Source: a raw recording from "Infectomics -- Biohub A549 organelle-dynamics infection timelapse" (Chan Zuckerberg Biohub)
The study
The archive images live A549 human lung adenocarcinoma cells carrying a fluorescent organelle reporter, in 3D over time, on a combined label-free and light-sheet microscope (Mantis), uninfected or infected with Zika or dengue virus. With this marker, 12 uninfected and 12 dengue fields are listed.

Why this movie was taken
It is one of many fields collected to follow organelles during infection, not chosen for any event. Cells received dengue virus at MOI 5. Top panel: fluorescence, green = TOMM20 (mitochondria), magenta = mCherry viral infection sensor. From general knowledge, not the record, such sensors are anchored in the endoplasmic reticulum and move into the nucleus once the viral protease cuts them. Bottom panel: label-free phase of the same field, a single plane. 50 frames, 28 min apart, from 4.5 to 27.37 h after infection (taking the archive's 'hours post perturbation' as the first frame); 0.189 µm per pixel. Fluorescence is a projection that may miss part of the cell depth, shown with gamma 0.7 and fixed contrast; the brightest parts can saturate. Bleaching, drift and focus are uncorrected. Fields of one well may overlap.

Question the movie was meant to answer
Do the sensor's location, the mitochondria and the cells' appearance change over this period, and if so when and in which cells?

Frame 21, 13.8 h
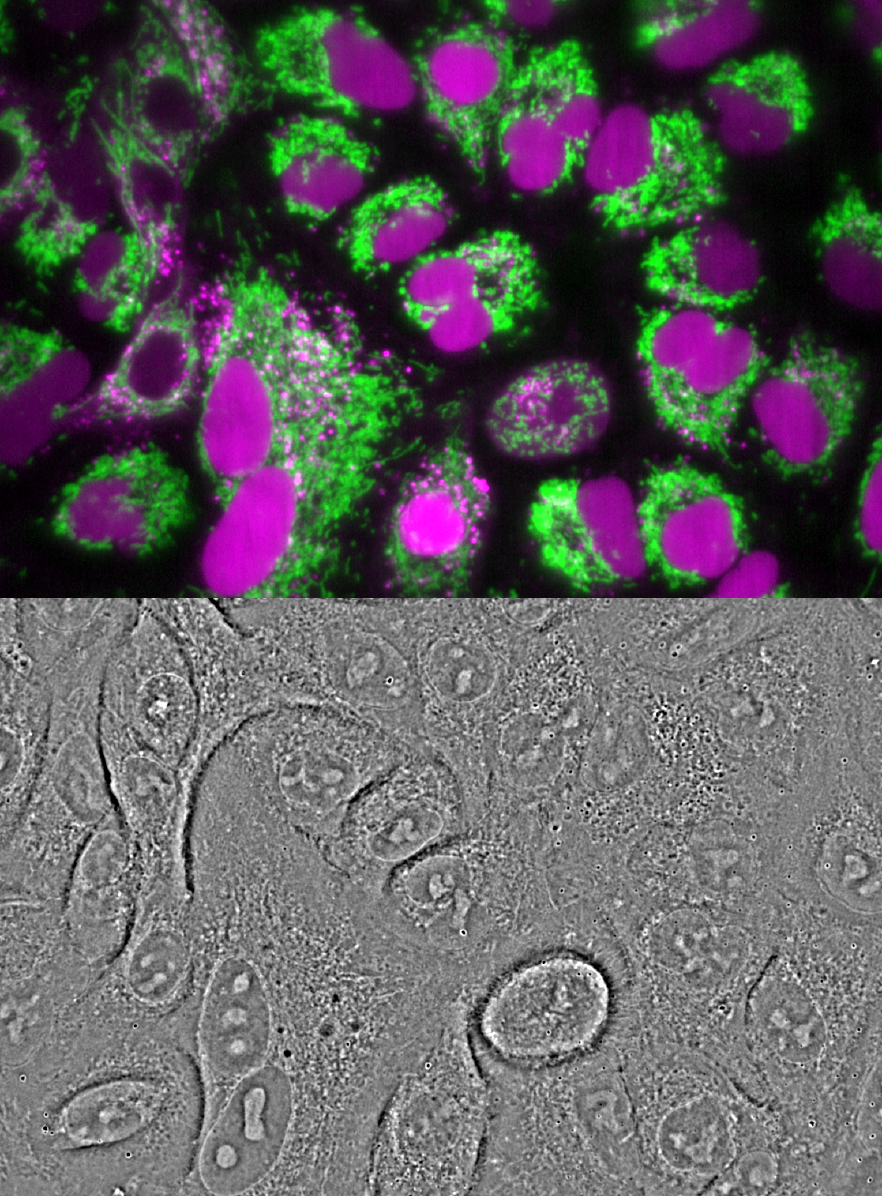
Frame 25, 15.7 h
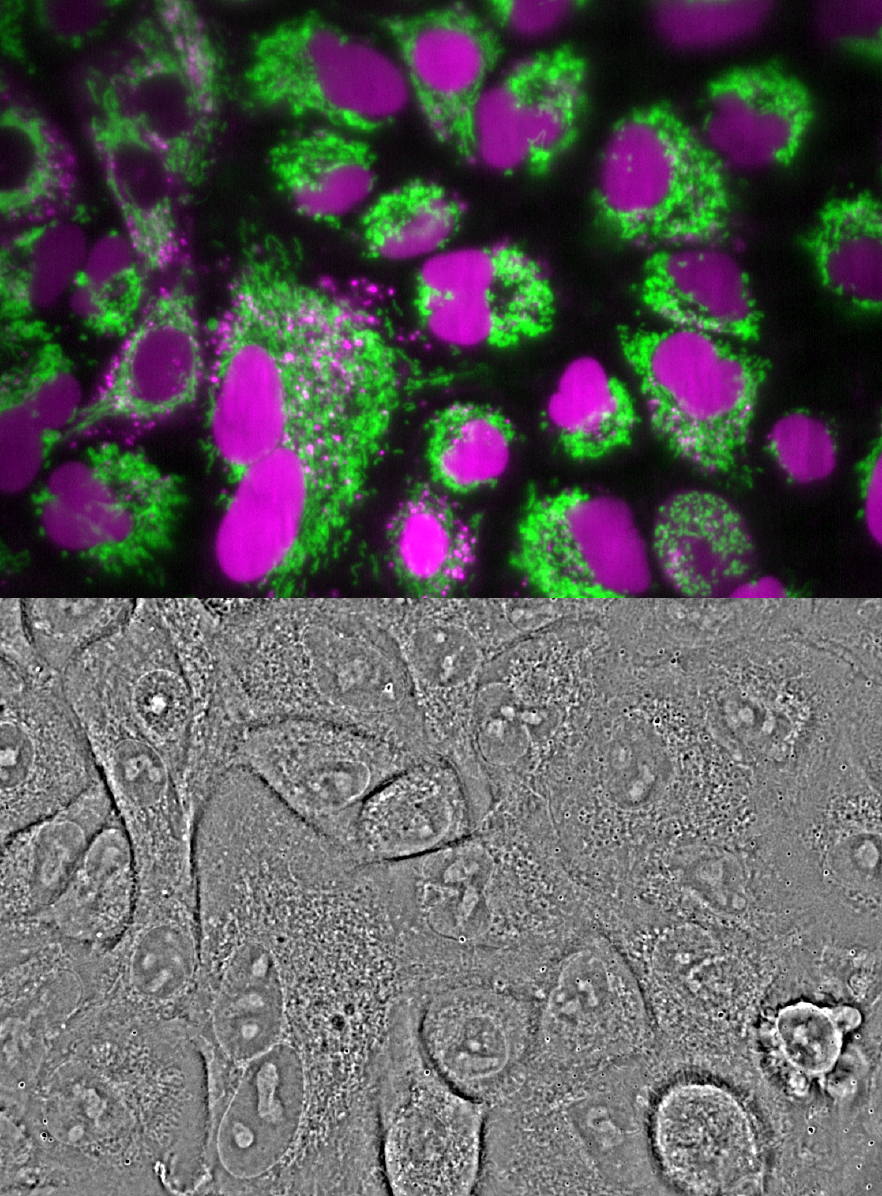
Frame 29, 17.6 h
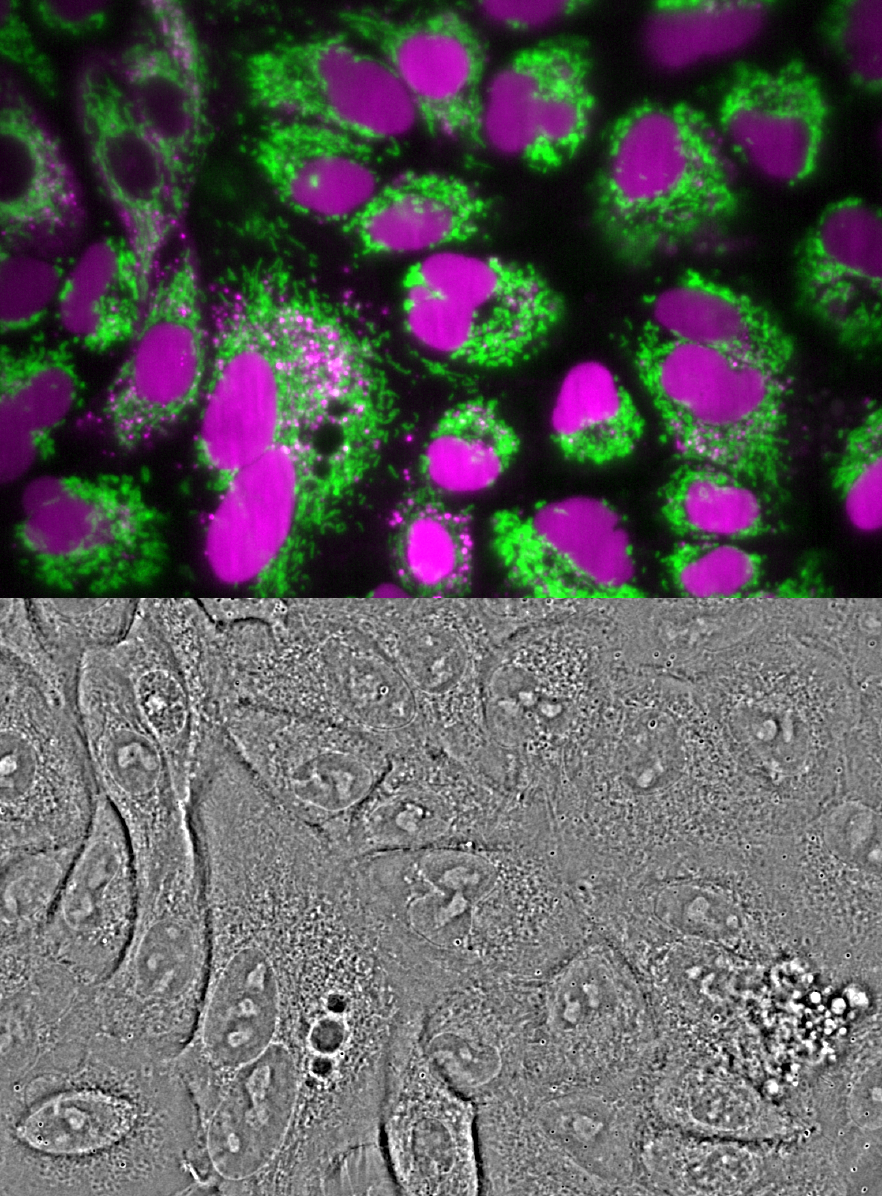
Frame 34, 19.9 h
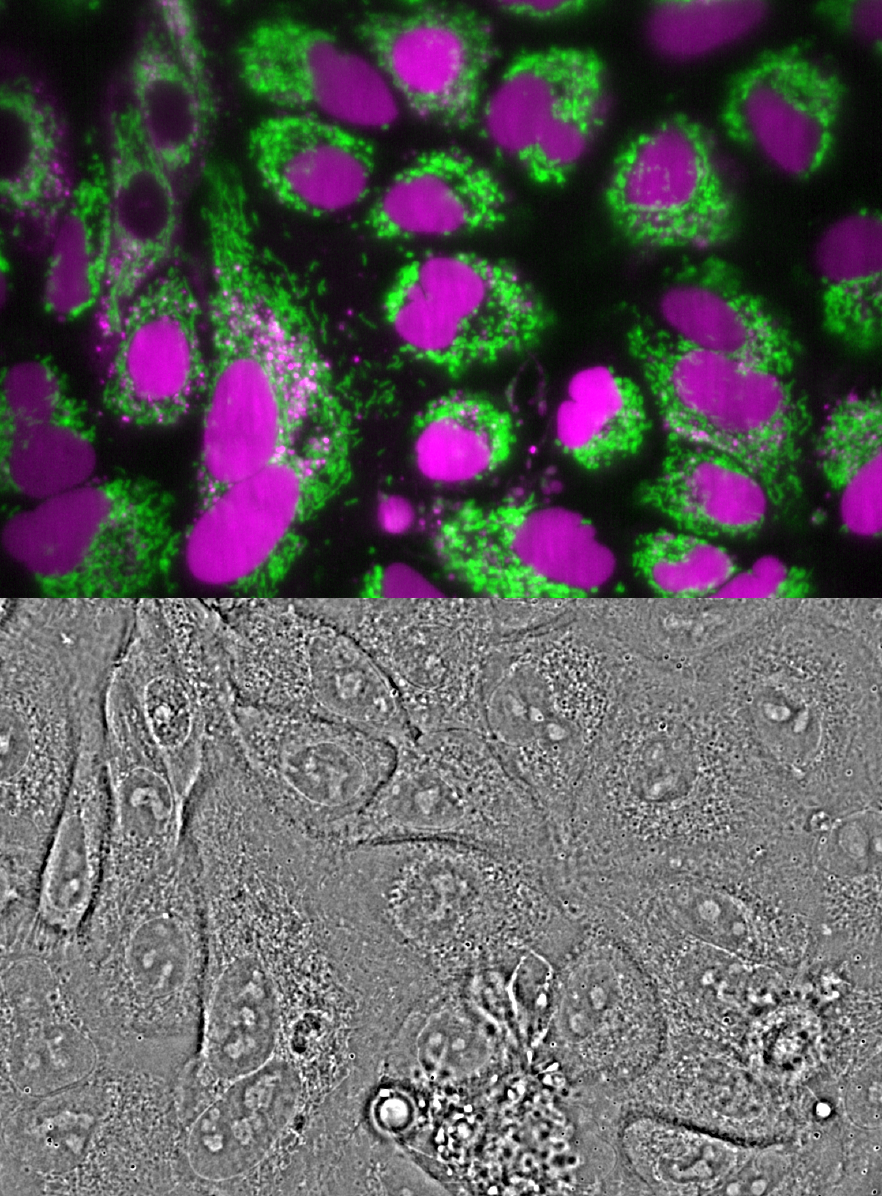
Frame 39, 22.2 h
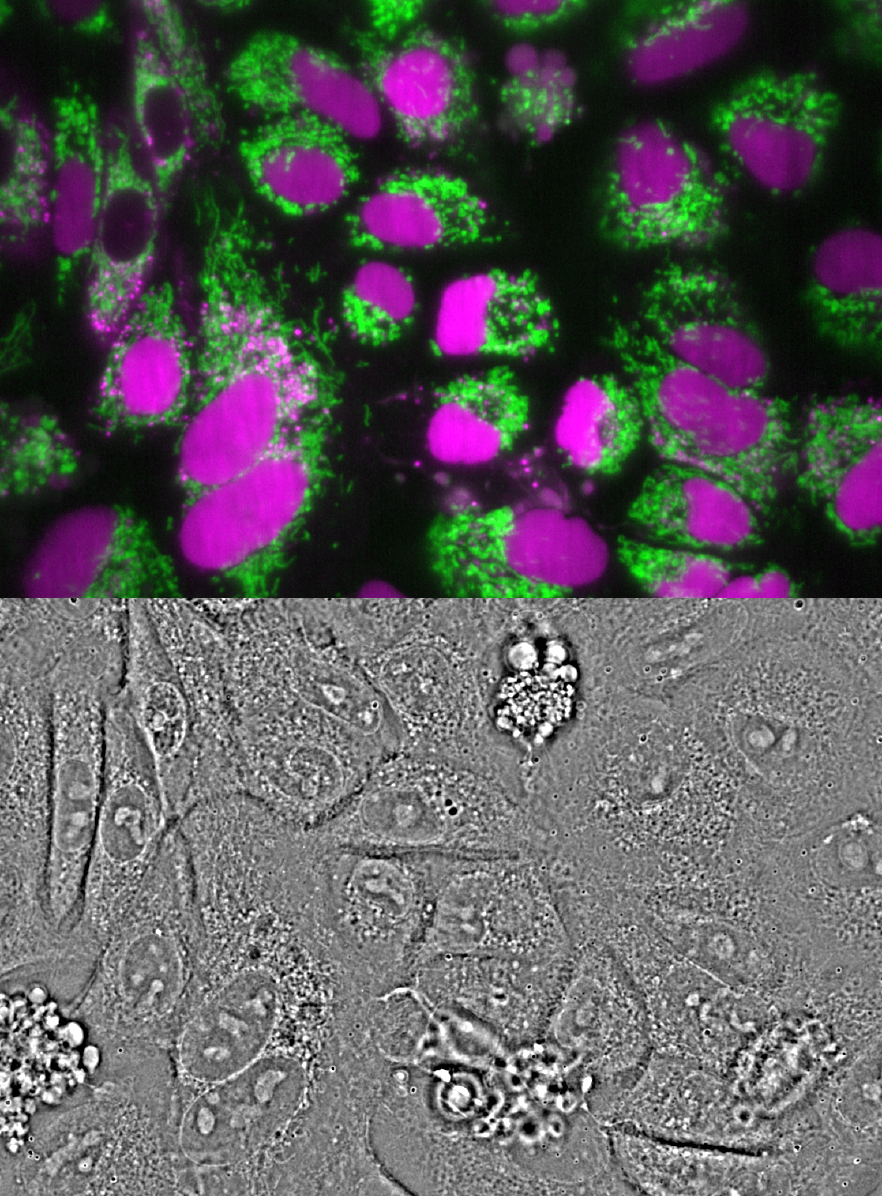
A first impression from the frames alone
A TOMM20-poor compartment indents the nucleus, is present before division, and reappears in daughters. Seen: from about 12.4 h mitochondria ring a TOMM20-poor zone set against a nuclear notch. After the 20.8 h mitosis one daughter shows a similar ring, with its nucleus flattened like a wall against it. The oval cell's daughters show caps or indentations at about 22-25 h, and one relaxes to a kidney shape by 27.4 h. These are among the brightest sensor nuclei. Established: dengue and Zika can gather ER into a doughnut around the centrosome that distorts the nucleus (PMC8699624), but a centrosome-Golgi region also excludes mitochondria. Inference: a viral compartment that must be dismantled or divided at mitosis and rebuilt would fit, and its relaxation in one cell suggests it is dynamic. The summary raised this; the loss-and-return through division is the part worth testing.

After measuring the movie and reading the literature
Mitochondria-poor zone beside nucleus in some infected cells
In about seven dengue-infected lung cells, mitochondria surround a mitochondria-poor patch beside a flattened or dented nucleus, and in one of three divisions followed the patch was seen before division, lost, and seen again in a daughter; no marker here shows whether it is viral, and cell-wide measurements did not separate infected from uninfected cells.

The tests that would identify this zone (ER, viral and Golgi labels, 3D, matched uninfected daughters) could not be run, and the comparisons that could be run did not favour infection. What remains is a description of about seven cells in two fields of one well.

Seen. In the central cell mitochondria part around a TOMM20-poor patch from about frames 16-18 until near division; they scatter in the rounded cell at frame 35, and its larger daughter shows a zone from about 38, ringed at 41-46. This full sequence was seen in 1 of 3 divisions. The oval cell had no clear ring before dividing, yet both daughters acquire rings or caps some 5-8 h later. Two sisters and a lobed cell in field_C_4_002000 look similar.

Measured. Nuclear concavity deepened in both oval daughters (0.51 to 1.06 and 0.62 to 1.43 µm), but declined in the big daughter, was nearly absent in the small one, and in the mother preceded the large zone (lobed by frame 5). Thus indentation by the zone is at most compatible with two cells, and not shown as a cause. The proposed relaxation is unsupported. The tracked zone index moved the wrong way in the mother and both oval daughters and was low in some cells without an obvious zone. It did agree in the big daughter and in the daughter in the other field.

Controls. Across hand-drawn profiles, core/rim green was 0.69 in 36 uninfected and 0.59 in 34 infected (p=0.19). Minimum-disc green gave 0.38 and 0.41 (p=0.20), with more low values in uninfected. Phase cores were rougher, not smoother, in infected cells (p=0.003), though the core/rim ratio did not differ (p=0.18). Bean-shaped nuclei are common in uninfected cells. By eye I saw no large ringed zone there, but I was not blind. The methods were noisy and missed visible cells, so they do not prove absence either.

Artefact. The fluorescence projection may omit depth and could create or hide a hole. The single-plane phase shows a disc by eye in the big daughter, but its texture ratio ranged from 0.69 to 1.08 between frames, so this is not excluded.

Meaning. The nearest opened paper, PMC8699624, already describes perinuclear toroidal Zika and dengue compartments with bean-shaped nuclei, dengue maturing at 48 h. I give an enlarged viral region 45%, an ordinary post-mitotic centrosome-Golgi region 40%, projection or rounding 15%. Left as new is one lineage's mitochondrial arrangement followed through division; that it is a viral compartment taken apart and rebuilt is untested.

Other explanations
1) Ordinary centrosome-Golgi region of small post-mitotic cells, about 40%. For: 5 of the 7 cells are daughters; its loss and return at mitosis is expected in any cell (established); bean or flattened nuclei against caps are common uninfected, including after division; no significant group difference in green. Against: uninfected caps look filled by eye. Not tested with matched daughters.
2) Projection, focus or rounding effect, about 15%. A projection of unknown depth could omit mitochondria above or below and create or hide an apparent hole; index values vary widely between frames. The phase channel is only one plane. By eye the big daughter shows a smooth disc at frames 41 and 44, but its core/rim texture ratio was 0.69 at f41, 0.88 at f44, 1.03 at f43 and 1.08 at f50, so phase does not exclude this.
3) Pre-existing lobed nucleus: explains the mother's notch, present before the large zone; it can coexist with 1 or 2.

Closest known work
Nearest opened: PMC8699624. Zika and DENV2 form a toroidal ER viroplasm by the nucleus, with the centrosome in its core (shown for Zika); nuclei are typically bean-shaped. The few mitotic Zika-infected cells had normal spindles and cytokinesis. Same: position, ring, nuclear shape. Differs: SNB19 cells, ER and viral markers; DENV mature at 48 h. Left as new: only the live mitochondrial arrangement through division, complete in one lineage.
PMC10754076 (passages): live Zika ER clusters converge into perinuclear compartments in HeLa cells, DENV also perinuclear; division events of compartments rarely recorded. Nothing on host mitosis in passages read.
PMC13517270 (passages): Zika NS3 builds a similar structure.
PMC9640912 (keyword passages): DENV protease/ER reporter; no hit for mitosis, division or daughter.
PMC11647624 (abstract only): vimentin at nuclear concavities in cancer cells, a non-viral cause of dents.
PMC4696832 (abstract only): DENV protease cleaves mitofusins.

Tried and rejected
All came out null, mixed or against. Wedge index over all nuclei: no relation to sensor. Core/rim green: p=0.19; it missed visible cases (oval daughters 0.83 and 0.64 from the line placements there, 0.34 for another cap near the top daughter pair was the oval-A line in that list being 0.34 first, so values depend on placement and order and I do not rely on any single one). Minimum-disc index: p=0.20, wrong direction. Enclosure-based track: returned no value for any cell, a failed method. Tracked zone index: wrong direction in mother and both oval daughters, and low in cells without an obvious zone. Phase SD: core SD higher in infected, p=0.003; the six focal measurements had core SD 18.9-26.7 and core/rim ratio 0.67-1.08, overlapping uninfected. Red core/rim: 1.50 versus 1.47, p=0.87, contaminated by nuclear glare, so sensor ER is neither shown enriched nor lost.

